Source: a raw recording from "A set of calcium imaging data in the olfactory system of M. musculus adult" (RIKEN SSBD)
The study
Two-photon GCaMP imaging in living mice of sensory neuron cell bodies, their axon terminals in glomeruli, and mitral/tufted (M/T) cell dendrites and cell bodies. The collection compares activity during nasal airflow (natural breathing, artificial sniffing or continuous flow) and during odors at several dilutions.

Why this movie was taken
It is one odor trial of many, not chosen for what it shows. The mouse is tracheotomized, with artificial sniffing (one cycle per 0.6 s, inferred). The indicator is GCaMP3 in M/T cells, probably dendrites in glomeruli (inferred). The odor is acetophenone 1:100 (read from the file label), lasting 12 s; onset near 55 s is inferred from other trials, so the end would be near 67 s. Both panels show the same 429 x 24 µm strip (0.66 µm per pixel). Top: fluorescence in gray. Bottom: dF/F against the mean of 48-53 s, blurred by 4 µm: black no change, red +30%, yellow +80%, white +150% or more, blue -25%, cyan -50%. The 264 frames, 0.106 s apart, each average 3 scans and cover 48.0-75.8 s of an 81 s recording. Motion and bleaching are uncorrected, and detector offset is not subtracted.

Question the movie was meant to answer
Does fluorescence change in this strip around the odor exposure or with the sniff cycle and, if so, where, when and in which direction?

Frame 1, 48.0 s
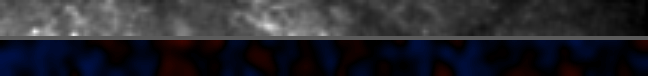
The strip probably crosses the glomerular layer of the olfactory bulb, where mitral and tufted (M/T) cells extend apical dendritic tufts to receive glutamate from sensory axons. From other work, sensory neurons sharing one odorant receptor converge on the same few glomeruli, while periglomerular and short-axon cells shape M/T output by inhibition within and between glomeruli. GCaMP3 in the M/T cells brightens as calcium enters through voltage-gated channels and NMDA receptors, so it follows depolarization and spiking with a lag of tenths of a second. Artificial sniffing draws air through the nose every 0.6 s, which can drive these cells even without odor, because sensory neurons also respond to airflow. Acetophenone will test which stretches are excited, suppressed or unaffected.

About 7 s before the expected odor, the M/T processes appear to be at rest. Resting fluorescence is patchy, with bright, fine-textured neuropil in one half, probably dense dendrites, and much dimmer tissue toward the far end, where labelling is sparser or the focus differs. Small, weak rises and dips are scattered along the strip, and no glomerulus-sized stretch changes as a unit. They are probably mostly noise, and one frame cannot reveal sniff-locked activity.

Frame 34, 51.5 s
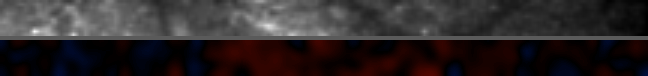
The M/T dendrites are already following the artificial sniff without odor: over these 3.5 s the bright middle neuropil rises and falls about every 0.6 s, through six cycles. Highs come near 48.4, 49.0, 49.6, 50.2, 50.8 and 51.4 s, with lows between them. The swing is about ±7% in the middle core and ±5% at the outer densely labelled end, but only 1-2% in the dim far tissue, and the mean stays flat.

The regularity rules out noise as the main source. From other work, airflow alone locks sensory neurons to the breathing rhythm, and most tufted and some mitral cells show sniff-locked calcium without odor in anesthetized mice (PMC7378796). Here each sniff probably releases a little glutamate onto the tufts.

A pulse of the brain in time with the pump could add to the signal. However, the tissue moves sideways by less than about 0.1 µm with this rhythm, fine dendritic texture is nearly the same at highs and lows, and the outer end peaks roughly 0.1 s before the middle. One shared focus shift would explain that poorly, although small movement in depth is not excluded.

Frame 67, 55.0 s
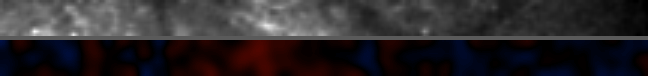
The M/T dendrites continue their sniff-timed cycle and show no odor response up to the expected onset. The middle neuropil swings with highs near 52.0, 52.6, 53.2, 53.8, 54.4 and 55.0 s and lows between them, most often between about -8% and +8%, around a steady mean. Weak airflow-driven sensory input, renewed with each artificial sniff, is the likeliest source, since the rhythm precedes the inferred acetophenone delivery.

The modulated stretch spans about 120 µm around and beside the middle core, enough for more than one glomerulus. The outer densely labelled end follows the same rhythm but peaks about 0.05-0.1 s earlier, so the two probably receive input at different sniff phases. A brightness change shared by the whole strip fits this poorly.

The dim far end carries only 1-2% of sniff modulation and sits about 3-5% below baseline from 53.7 to 54.5 s, then returns close to it by 55.0 s. So small a dip, in such dim tissue, does not count as inhibition. Its weak modulation may mean little airflow-driven input, or that detector offset hides it.

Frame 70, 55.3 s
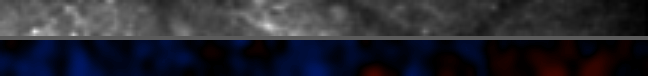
The M/T dendrites are in the falling phase of an ordinary sniff cycle, and acetophenone has not yet changed their calcium. The middle core is at its high near 55.0-55.1 s, about +7%, and falls to about baseline by 55.2-55.3 s, while its neighbours reach about -5%. The fall comes on the schedule of the preceding cycles and is no larger than theirs.

A drop within 0.2-0.3 s is compatible with calcium clearance after a small pulse of sensory glutamate. From other work, GCaMP3 signals in beating cardiac cells decay in about 0.2 s (PMC4630588), so the indicator can follow such a rhythm, with some blurring. A minor contribution from tissue pulsation remains possible.

The outer densely labelled end reached its low slightly earlier, at 55.2 s, and is already turning upward at 55.3 s, as in earlier cycles. The far end moves from about -2% to +2%, which is within its fluctuations. A dip shared by sniff timing gives no evidence for early odor-evoked inhibition.

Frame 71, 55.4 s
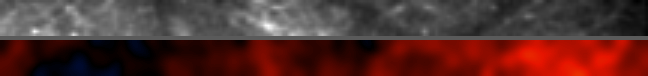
The M/T dendrites have probably begun to respond to acetophenone, and they do so along most of the strip within the same 0.1 s. The far tissue gains most, from about +2% to +27% over roughly 90 µm, about one glomerulus. The middle core rises from about baseline to +14%, the tissue between them to +13%, and the outer densely labelled end from about -3% to +9%. Odor-activated sensory axons would release glutamate onto the tufts, and depolarization and spiking would let calcium in.

The far stretch is driven hardest but does not clearly start first, and the outer end seems slightly ahead, as it is in the sniff cycle before odor. The start falls where the next sniff-timed rise was due, so this is probably the first sniff to carry enough odor. Because odor onset is itself inferred from such rises, the true delay cannot be measured here.

Only a patch in the densely labelled half stays near baseline, which suggests little sensory drive there. Bright texture stays in place, and a rise several times the earlier swing makes motion a poor main explanation.

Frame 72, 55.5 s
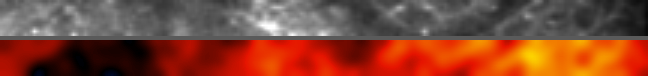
The acetophenone response is strengthening together in nearly all M/T dendrites of the strip, with unequal strength. In 0.1 s the far, dimly labelled tissue climbs from about +27% to +55%, with brightest parts near +70%, and a strong rise now covers roughly 180 µm, wide enough for more than one glomerulus. The middle core goes from about +14% to +37%, its neighbours to about +28%, and the outer densely labelled end to about +19%. A less active gap of some 20 µm, containing a rounded body, separates middle and far tissue, so they are probably different glomeruli with their own sensory input.

Simultaneous growth fits one odor-carrying sniff reaching several glomeruli, with the far one driven harder rather than clearly earlier. Thin branching processes in the far tissue brighten in place, which fits calcium entering dendrites and makes motion a poor main explanation.

A patch in the densely labelled half gains only a few percent, so recruitment is selective, and it shows no early inhibition. Amplitudes in bright and dim tissue are not strictly comparable, because detector offset remains.

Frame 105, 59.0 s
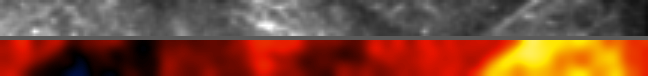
The acetophenone response has peaked and begun to adapt slowly, while every sniff adds a fresh calcium pulse. The far M/T dendrites form a sharply bounded domain 70-95 µm long, about one glomerulus, with an oblique edge along a process that brightens. Their average cycles every 0.6 s: highs reach about +104% at 56.2 and 56.8 s and about +90% by 58.6 s, with lows of +65-80% between them. This tissue is one strongly driven unit; the tissue beside it is much less active, so the strong response need not span several glomeruli.

The middle core cycles in step, its highs falling from about +67% to +53%, and the tissue between it and the far unit from about +50% to +34%. Most of the apparent loss at 58.4 and 59.0 s is sniff phase, since both moments are lows or early rises.

The modest decline of the highs could reflect sensory adaptation or periglomerular inhibition. From other work, glutamate input to M/T dendrites often adapts over successive inhalations (PMC8059884). The weakly responsive patch reaches about +10-14% at 56-57 s, then slips back toward baseline, too little to claim suppression.

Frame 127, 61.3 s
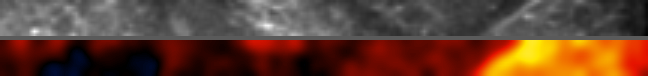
The M/T dendrites of the far glomerulus stay strongly active, so acetophenone input is probably still arriving with each sniff. Their average rises and falls through four regular cycles, with highs near 59.2, 59.8, 60.4 and 61.0 s at about +88-91% and lows near 59.5, 60.1, 60.7 and 61.3 s at about +62-67%, within the same oblique boundary. The low at 61.3 s is an ordinary trough, only slightly deeper than those before it.

Weaker dendrites cycle with them. The middle core falls from highs of about +50% to about +43%, and its low at 61.3 s is near +13%, so its carry-over between sniffs is shrinking faster than that of the far unit. Each sniff probably renews glutamate release while calcium partly clears in between. The rhythm continues the sniff-timed cycle present without odor, now larger in the far tissue and middle core. Tissue pulsation may add a little.

One patch in the densely labelled half stays within a few percent of baseline and dips slightly at each low. It moves with the same cycle as its neighbours, so lateral inhibition is not needed to explain it.

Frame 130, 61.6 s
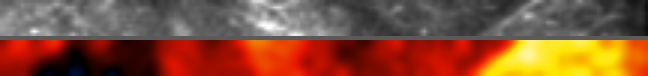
The M/T dendrites are probably receiving another odor-carrying sniff. Within about 0.2 s, calcium recovers from the 61.3 s low in the responsive stretches, then largely levels off by 61.6 s. The far glomerulus climbs from about +60% to +80% within the same oblique boundary. The middle core goes from roughly +10% to +38%, starting at one side of the strip and spreading across it. A fresh pulse of sensory glutamate on calcium left from earlier sniffs would explain a strong unit that only ripples while weaker dendrites nearly return to baseline between pulses.

The outer densely labelled end rises first, from about +10% to +23% in 0.1 s, and is already falling at 61.6 s, while the middle core and far glomerulus peak about 0.1 s later. The same lead is present before odor, so it probably reflects when in the sniff each glomerulus receives its input.

This high follows the one at 61.0 s by one sniff period, which supports sniff locking, although there is no airflow trace. The patch in the densely labelled half rises by only a few percent, so it probably receives little acetophenone input; inhibition is not shown.

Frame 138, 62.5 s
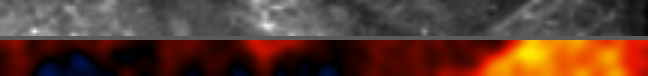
The M/T dendrites go through a full cycle of calcium gain and loss and most of the next, consistent with one more odor-carrying sniff. Their signal falls from the 61.6 s high to a low at 62.0 s, recovers by 62.2 s and falls again by 62.5 s. Highs about 0.6 s apart continue the rhythm seen since before odor, so sniff locking is likely even without an airflow trace. The far glomerulus swings between highs of about +82-84% and lows of +55-60%. These highs nearly match each other but lie about one fifth below those at 56-57 s, so its response adapts slowly rather than not at all.

The middle core halves from about +40% to +20% within 0.3 s and is near +14% at 62.5 s, while neighbouring dendrites come close to baseline. Calcium clearance with GCaMP3 can be about this fast: its decay is near 0.2 s in beating cardiac cells (PMC4630588). Rhythmic focus shifts are therefore not required, though they may enlarge the swing a little.

The low patch in the densely labelled half deepens by only a few percent at the lows, in step with everything else. Its dips remain weak evidence for inhibition.

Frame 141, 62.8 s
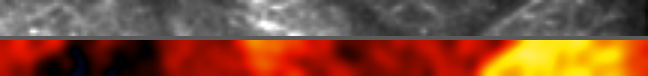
The M/T dendrites are probably answering the next odor-carrying sniff. The outer densely labelled end already rises between 62.5 and 62.6 s, while most other stretches barely move; they then climb within about 0.2 s to a high at 62.8 s, about 0.6 s after the 62.2 s recovery. The repeat at the expected time supports sniff locking, though there is no airflow trace.

The far glomerulus rises from about +55% to +77% within the same oblique boundary. This high is only a few percent below the previous one but about one quarter below those at 56-57 s, so its drive declines slowly. The middle core goes from roughly +10% to +38%, again led by one side of the strip, and its neighbours move from near baseline to about +22%. The same spatial order over separate cycles suggests fixed differences in the strength and timing of sensory input. The tissue hardly shifts sideways with this rhythm, so calcium is the likelier cause, but a small change of depth could add to the swing.

The low patch stays about 5% below baseline, then returns to about baseline at the high. Weak or absent input explains this as well as inhibition does.

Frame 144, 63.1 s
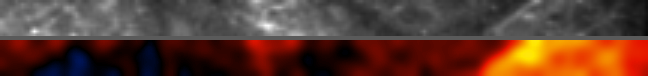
The M/T dendrites are probably between sniffs, losing calcium as the last pulse of sensory glutamate fades. The signal declines stepwise over 0.3 s to a low at 63.1 s, about one sniff period after the 62.5-62.6 s low, so the falling phase repeats on schedule too.

The far glomerulus falls from about +77% to +72% by 62.9 s and to about +50% by 63.1 s, staying highest beside the process along its oblique edge, where dendritic drive may be strongest. The middle core falls from about +43% to +36% and then +15%, and its neighbours approach baseline. As a share of the whole swing, the two fall at almost the same time; only the outer densely labelled end is clearly earlier, having dropped by about half of its swing at 62.9 s. The far unit therefore keeps more calcium between sniffs because its drive is stronger, not because it lags.

The low patch in the densely labelled half reaches about -6%. Because this coincides with the general fall, inhibition remains unproven.

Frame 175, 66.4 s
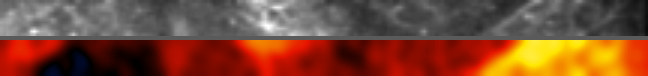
The M/T dendrites are still following acetophenone-carrying sniffs about 11 s after the inferred onset, and their response has settled into a steady rhythm. Five full cycles pass between the lows at 63.1 and 66.1 s, followed by a high at 66.4 s. An apparent slow build-up across widely spaced moments comes only from catching each cycle nearer its peak.

The far glomerulus alternates between highs of about +74% and lows of about +50% with almost no further loss, and the middle core between about +37% and +11-13%. The early decline has thus levelled off, with far highs about 30% and core highs about 45% below their values at 56-57 s. Continued sensory input that has partly adapted would explain this. The outer densely labelled end keeps nearly all of its response, at about +24-30%, so adaptation does not simply follow response strength.

The low patch in the densely labelled half swings by a few percent with the sniff, but its deepest part has slipped from about +4% early in the odor to about -5%. Weak lateral inhibition or a slowly falling baseline could cause so small a deficit.

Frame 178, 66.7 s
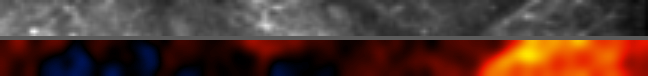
The M/T dendrites are probably in the falling phase between sniffs, losing calcium as the latest pulse of sensory glutamate fades. The decline is progressive over 0.3 s from the cycle high at 66.4 s. High and low at 66.4 and 66.7 s fall about six sniff periods after those at 62.8 and 63.1 s, so the rhythm has held its timing.

The far glomerulus drops from about +68% to +45%, again staying highest beside its oblique edge, while the middle core falls from roughly +36% to +8% and its neighbours come close to baseline. This is close to other recent lows, so odor offset, expected near 67 s, cannot yet be recognized.

The low patch in the densely labelled half broadens slightly, to about -6% in its deepest part, and a stretch beside the middle core that was active at 66.4 s also slips just below baseline in places. A gradual lowering of baseline or of ongoing drive shared by this half would explain both, which weakens the case for patch-specific lateral inhibition.

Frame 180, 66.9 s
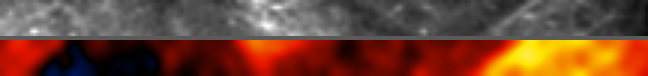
The M/T dendrites probably receive another effective sniff, so acetophenone input seems to continue up to the expected offset. Calcium rises from the 66.7 s low, and the 66.9 s level comes about seven sniff periods after the 62.8 s high. A last sniff drawing residual odor would look the same.

The outer densely labelled end climbs first, making most of its rise by 66.8 s, from about +8% to +21%. The middle core goes from about +8% to +19% and then +33%, led by the same side of the strip as before, while the far glomerulus goes from about +45% to +52% and then +64%. Middle and far dendrites thus complete similar shares of their rise at each moment. The lead of the outer end, also present before odor, suggests that its glomerulus receives input earlier in the sniff or through faster sensory neurons.

The stretch beside the middle core recovers above baseline, whereas the low patch stays about 5% negative in its deepest part. That favours weak or absent input there, with inhibition possible but unproven.

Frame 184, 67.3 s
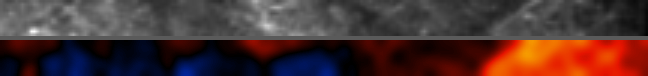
The M/T dendrites are losing calcium after the 66.9-67.0 s sniff response, and this fall goes deeper than earlier lows, possibly as acetophenone delivery ends. The low at 67.3 s comes about one sniff after that at 66.7 s, so a normal between-sniff decline explains its timing but less well its depth. The next high, due near 67.6 s, should help separate the two.

The weaker dendrites fall to near baseline: the middle core goes from about +33% to +5%, and the outer densely labelled end, again the first to turn, from about +26% to +3%. The far glomerulus holds until 67.1 s, then drops from roughly +60% to about +38%, probably because its stronger drive left more calcium.

Tissue flanking the middle core now dips to about -10% in places, at least as low as the patch I singled out for possible lateral inhibition. A drop of this size in 0.4 s is too quick for bleaching; broad loss of sniff-driven input or wider inhibition fits better, with a small focus shift still possible.

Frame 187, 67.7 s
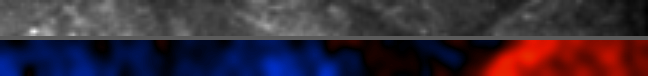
The M/T dendrites have probably lost their acetophenone drive: the sniff-timed high due near 67.6 s does not appear, and calcium keeps falling through 67.7 s. The deep low at 67.3 s therefore looks like the start of odor offset rather than an ordinary trough, close to the expected 67 s.

The far glomerulus fades smoothly from about +38% to +19%, highest along its oblique edge. Halving in about 0.3 s fits calcium clearance and GCaMP3 decay without a fresh pulse of sensory glutamate. The middle core, with less calcium to lose, goes from about +5% to -11%.

Most of the densely labelled half is now about 5-10% negative, so the old low patch no longer stands apart. The small sniff swing present before odor is missing too, so these dendrites have lost airflow-driven activity as well as odor drive. Suppression after odor or fatigued sensory neurons could do this.

Within the falling middle neuropil, a small curved structure starts to stand out. Because it holds its signal while everything around it dims, it is probably one neuron or dendrite behaving differently at odor offset rather than a sign of focus shift.

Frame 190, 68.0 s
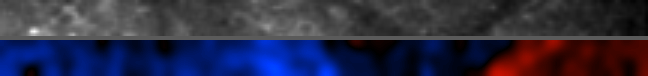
The M/T dendrites continue to lose calcium, with no new sniff response, which strengthens the reading that acetophenone drive has ended. The far glomerulus falls from about +19% to +8%, as expected when calcium clearance and GCaMP3 decay proceed without fresh sensory glutamate. Its last excess stays strongest along the oblique edge, while the weakly active tissue beside it slips to or just below baseline.

The middle core sinks to about -20%, while most of the densely labelled half sits near -10%. Bleaching is too gradual to explain so large a drop since 67.0 s by itself. Suppression after odor, or loss of the airflow-driven activity that was part of the resting baseline, is more plausible.

One structure in the middle neuropil escapes this fall. A hollow arch about 15-20 µm wide stays near its resting brightness and now stands out, like a cell body with an unlabelled nucleus. It may be a tufted or other juxtaglomerular cell that is active at odor offset, or simply one spared from the suppression; offset-responsive cells occur around glomeruli in other work (PMC3578271). A curved dendrite could look similar.

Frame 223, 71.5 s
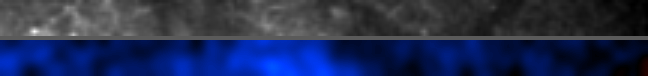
The M/T dendrites of the far glomerulus complete their return to rest, so the excitatory acetophenone response is over: their average reaches baseline by 68.4-68.5 s and settles about 3-5% below it. Calcium clearance without fresh sensory input explains this.

The middle neuropil instead stays below rest, near -20% in its core over the first 2 s and about -17% on average near the end. The deepest part covers roughly 70 µm, about one glomerulus, and includes dendrites that odor had excited. Sniff-timed swings there are only about 1-2% until about 70 s, a quarter of their size before odor, then begin to return, first at the outer densely labelled end. Loss of sniff-driven input, by sensory fatigue or inhibition, would lower both the mean and the swing. From other work, suppressed M/T calcium usually accompanies reduced glutamate input (PMC8059884). The far glomerulus sinks less, perhaps because it had little airflow-driven activity to lose.

The hollow arch in the middle neuropil stays at or a few percent above rest until about 70.3 s, then joins the low by about 71 s. Its brief, local signal fits an offset response or delayed suppression of one cell better than a focus change.

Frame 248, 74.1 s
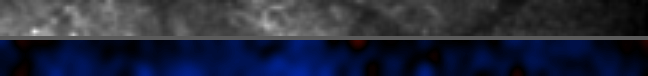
The M/T dendrites in the middle neuropil are recovering, and their sniff-timed modulation returns without acetophenone. Highs of the middle core near 71.9, 72.4, 73.0, 73.6 and 74.1 s rise from about -15% to -7%, while the lows between them rise from about -22% to -15%. The swing has grown to about ±3-4%, about half its size before odor, at the same 0.6 s period.

Both the mean and the rhythm thus come back together, which fits sensory neurons or their terminals regaining airflow-driven activity, or inhibition of them fading. Bleaching would not recover, and slow focus drift would not be expected to restore the rhythm. From other work, adaptation after a longer odor exposure lies mainly in the sensory neurons and lasts minutes (PMC4585128), so a partial recovery within seconds may involve additional processes.

The outer densely labelled end also recovers, to about -3% at its best, and again leads the middle slightly. The far glomerulus stays about 5% below baseline with no renewed excitation. Bleaching or drift could account for that small, steady deficit.

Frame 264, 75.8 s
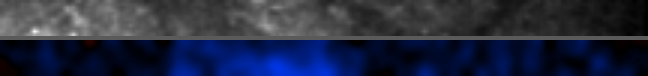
The M/T dendrites remain without excitatory drive from acetophenone, and the middle neuropil has recovered only partly about 9 s after the inferred offset. Its core averages about -10% over this stretch, roughly half the deficit seen at 68-70 s, and swings with the sniff: highs near 74.2, 74.7 and 75.4 s reach about -4 to -7%, and lows near 74.5, 75.2 and 75.7 s reach -15 to -18%. The sniff modulation is therefore re-established, about two thirds as large as before odor.

The low at 75.8 s is the trough of this rhythm rather than a renewed loss. The outer densely labelled end is near baseline at that moment because it leads the middle by about 0.1 s and is already rising. Neither uniform bleaching nor slow drift explains such phase-shifted swings; returning airflow-driven input does.

Whether the remaining deficit reflects lasting inhibition, sensory fatigue or some bleaching stays open. The far glomerulus, the most strongly excited unit, stays about 5% below baseline with little sniff modulation. Its reversible rise remains the clearest odor response here.

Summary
Mitral/tufted (M/T) dendrites receive odor input from sensory axons in glomeruli, and GCaMP3 reports the calcium that depolarization and spiking let in. Before odor (48.0-55.3 s) the middle and outer dendrites already rose and fell about every 0.6 s, by about ±5-7%. At 55.4-55.5 s, probably the first acetophenone-carrying sniff, nearly the whole strip brightened together. One far domain, 70-95 µm long and probably one glomerulus, was driven hardest: its highs averaged about +104% at 56-57 s and declined to about +74% by 63-66 s, with lows near +50%. Middle-core highs fell from about +67% to +37%. Each sniff added a calcium pulse throughout. After the 66.9-67.0 s high no further peak came. The far glomerulus was at rest by about 68.5 s, whereas the middle neuropil fell to about -20% and lost most of its sniff rhythm. Mean and rhythm then partly recovered together, to about -10% by the end. A hollow arch in the middle, perhaps one cell, stayed near rest until about 70.3 s while its surroundings dimmed.

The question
The movie answers it largely. Fluorescence clearly rises around odor exposure: it begins at 55.4 s in most stretches, is strongest in the far glomerulus (62.8 s), weaker in the middle and outer end, and near zero in one densely labelled patch. It is falling for good by 67.3 s. Sniff-cycle modulation, with a 0.60 s period, is present before and during odor, nearly absent just after it (68-70 s), and returning by 72-75 s. There is no airflow trace, but the outer end leads the middle by 0.05-0.1 s, the tissue shifts sideways by less than about 0.1 µm with the rhythm, and three other trials of this strip show the same pattern. Motion in depth could add a little. A decrease after odor is also real: it appears in all four trials and partly recovers, so bleaching alone does not explain it. Inhibition is unproven.

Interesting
1. Adaptation differs between stretches: from 56-57 to 66 s, highs fall by about 30% in the far glomerulus and 45% in the middle core, but little at the outer end. Sensory adaptation or glomerular inhibition may differ between inputs. I am fairly sure of the contrast, unsure of the cause. Sensory-terminal imaging and local GABA receptor block would test it.

2. After odor, the drop in mean signal and the loss of sniff rhythm occur together and recover together. This suggests that airflow-driven input, part of the resting signal, is briefly lost. From other work, suppressed M/T calcium usually accompanies reduced glutamate input (PMC8059884). Confidence is moderate. Glutamate imaging on the same dendrites, and trials with airflow stopped, would test it.

3. The hollow arch, about 15-20 µm wide, holds its signal for about 3 s after odor, and does so at the same place in the two other trials with the same focus. It may be an offset-active or spared juxtaglomerular cell; offset responses are known in such cells (PMC3578271). The event is clear, the identity is a guess. A depth stack and varied odor durations would test it.

